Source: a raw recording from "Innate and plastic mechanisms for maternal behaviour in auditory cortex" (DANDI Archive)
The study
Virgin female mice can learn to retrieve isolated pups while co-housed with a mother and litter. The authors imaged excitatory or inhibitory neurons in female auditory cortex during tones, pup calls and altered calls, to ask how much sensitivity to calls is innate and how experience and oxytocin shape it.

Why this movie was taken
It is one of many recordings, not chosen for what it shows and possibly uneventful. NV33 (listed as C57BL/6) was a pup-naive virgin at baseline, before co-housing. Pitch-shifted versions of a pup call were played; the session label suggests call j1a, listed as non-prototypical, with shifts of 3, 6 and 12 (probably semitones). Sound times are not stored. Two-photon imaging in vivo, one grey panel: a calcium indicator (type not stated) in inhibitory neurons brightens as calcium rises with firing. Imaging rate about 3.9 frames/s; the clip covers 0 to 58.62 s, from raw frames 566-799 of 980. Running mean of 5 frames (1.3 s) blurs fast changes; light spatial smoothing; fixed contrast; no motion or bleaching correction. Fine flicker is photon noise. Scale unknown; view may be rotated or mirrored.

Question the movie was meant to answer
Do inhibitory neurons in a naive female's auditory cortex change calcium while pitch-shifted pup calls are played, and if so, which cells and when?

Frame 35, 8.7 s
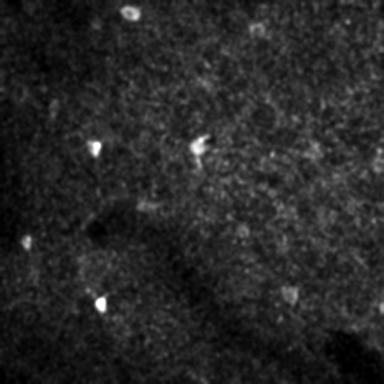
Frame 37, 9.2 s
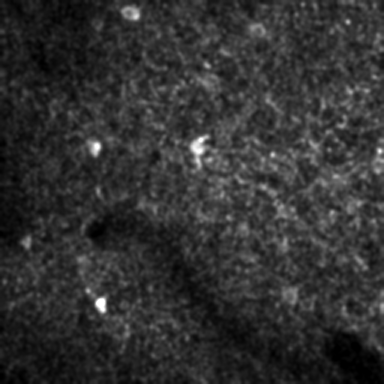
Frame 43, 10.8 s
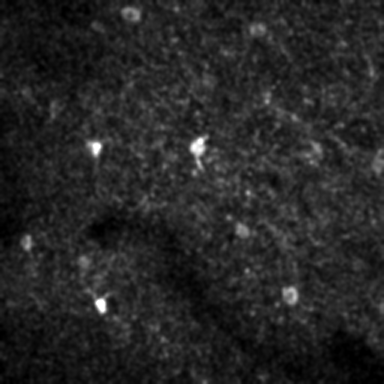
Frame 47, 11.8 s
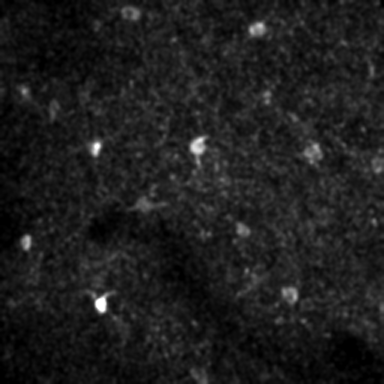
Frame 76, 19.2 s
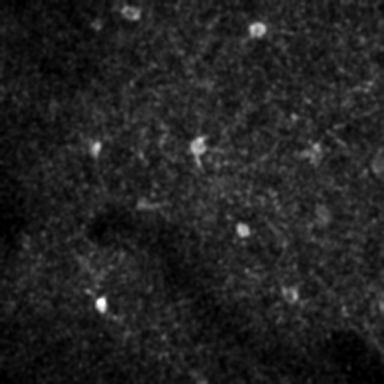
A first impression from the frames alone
Neuropil response sizes fit a three-step repeating order, as three pitch shifts played in rotation would give. Seen: five neuropil calcium rises, 10.2 s apart, peak at about 2.5, 1.5, 1.1, 3.1 and 1.6 times rest (values from the notes). Taken in threes, the fourth resembles the first and the fifth resembles the second. The session label lists three shifts: 3, 6 and 12. Inference: if the shifts were played in fixed rotation, these interneuron processes would prefer one shift and nearly ignore another, before any pup experience. Caution: ranks of five random values would group this way about one time in five. The real set may be shuffled or include more sounds, and arousal or movement may set response size.

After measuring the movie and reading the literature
Brain's sound responses repeat in a three-step order
In four of four recordings from three mice that had never met pups, fibres of inhibitory nerve cells in the hearing cortex lit up about every ten seconds in a repeating strong, medium, weak order, faint in one mouse, as expected if three versions of a pup call were played in fixed rotation; the sound log needed to prove it is missing.

The claim needs a stimulus log, and there is none; nor can ticks outside the clips be read. What follows is inference from repetition.

The first reader saw five diffuse brightenings of interneuron neuropil about ten seconds apart and guessed from their sizes that three sounds were rotating. The sizes are real: 2.21, 1.47, 1.13, 2.59 and 1.50 times baseline, same order on both sides of the vessel, though the third is not separable from background. The reader missed an off-tick rise at 37.6 s, with a 3-pixel shift, just before the largest response. Five values alone are borderline (p 0.063), weaker still without that largest response.

The guess predicts other recordings. Numbering ticks from the raw start, I took order and phase from this movie. Three of three other pitch-shift recordings follow it on peak size: 12 of 12 between-class pairs in the same mouse, 8 of 8 in NV28, 11 of 12 in NV47 (exact joint p 2e-5). The same mouse's tempo recording does not, 7 of 12. The running mean cannot create such structure.

Several results weaken this. On rise above pre-tick level NV47 falls to 8 of 12, and the joint p to 0.003 or 0.015. A clip-edge tick in NV28 breaks the order; with it the joint p is 1.6e-4. I chose the measure after seeing the traces. And the tone recording, from another mouse, also has every third tick large (p 0.012), though more than three tones should have been played; a self-generated cycle is therefore a live, if small, rival. Its best counter is that the pitch recordings share absolute phase across three mice and the tempo recording shows no cycle.

So a three-step order is seen in 4 of 4 pitch-shift recordings from 3 naive mice; a fixed rotation of three sounds is the best cause, about 88%. Near-neglect of one sound is seen in 2 of 3 mice. Which shift is which is open: the label reads 6, 3, 12 semitones, and if that is the playing order, responses grow with shift size. Downward shifts would move the call toward better hearing (PMC4526676), making audibility the favoured, untested mechanism. Neuropil maps do not show separate processes for separate sounds, and somata share no preference.

The source paper could not be opened; its abstract covers tempo, not pitch. The practical gain is that missing stimulus identity may be recoverable from tick number. The stimulus script, or all 24 ticks of the full recordings, would decide it.

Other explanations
1. Chance: held-out p 2e-5 (1.6e-4 with the edge tick; 0.003-0.015 on the rise measure); <2%.
2. Self-generated cycle (adaptation or slow state, every third sound answered): FOR, the tone recording shows a period-3 series without an expected three-sound set. AGAINST, 3 of 3 held-out pitch recordings share the main movie's absolute phase and order: by my arithmetic 1 in 27 if only phase is free, 1 in 216 if order is free too; and the tempo recording of the same mouse, with the same 40-frame spacing, shows none (7 of 12 pairs; period-3 R2 0.07, p 0.93). A deterministic cycle restarted at each session start is not excluded; about 5%.
3. Longer fixed sequence with repeats, e.g. period 6: no gain (71%), but windows of 5-6 ticks cannot exclude it; about 5%.
4. Movement or arousal sets size: seen before 1 of 4 large NV33 ticks (3.2 px; the other three at most 0.5 px). It may inflate single responses; as cause of the shared order <2%.
5. Focus change: rejected for tick responses (fixed latency, both sides of the vessel, mostly no displacement); open for the raw 715 event.
Within the rotation account: audibility, loudness or speaker output rather than a preference for pitch as such, favoured at about 75%, untested.

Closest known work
Nearest that I opened: PMC4526676 (passages): the mouse is most sensitive at 15-25 kHz and less so in high ultrasound. Same: would predict larger responses if a call is lowered. Differs: electrophysiology of periphery and midbrain, no cortical inhibitory calcium, no shifted pup calls. Left as new: only the three-step neuropil order, in 4 of 4 recordings of 3 mice, and its use to recover missing stimulus identity.
PMC5128782 (passages): cortical multiunit tuning to tones and ultrasound in naive females and dams; not inhibitory-specific, no shifted calls.
PMC11538960 (passages): two-photon responses to USVs and tones in developing cortex; neuropil used for subtraction.
PMC13321355 (passages): c-Fos responses to pup calls; no pitch shift in the passages read.
PMC8387235 (passages): cortical pup-call responses during co-housing; no pitch shift in the passages read.
PMC4073926 (not opened; abstract opening): rat A1, natural and temporally transformed USVs.
PMC7677212 (source) and PMC6795264 (Cohen & Mizrahi 2015): could not be opened.

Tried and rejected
Periods 2, 4, 5, 6: no gain over 3 in pitch recordings. Tempo control at period 4 gave R2 0.97, p 0.047, one of many tests on six ticks, not pursued. Spatial identity of neuropil maps: does NOT support class-specific processes; medium maps correlate with strong maps about as well as with each other (across the two NV33 recordings, fields r 0.90), so one population changing gain fits as well. Somata: best-class counts for classes 0/1/2 are main 3/4/5, rec_15980881 9/1/1, NV28 3/5/0, NV47 4/2/13, i.e. no shared preference. Soma dimming during neuropil rises is confounded by earlier activity and ring subtraction. The main movie alone is not enough: any three-step order p 0.063.

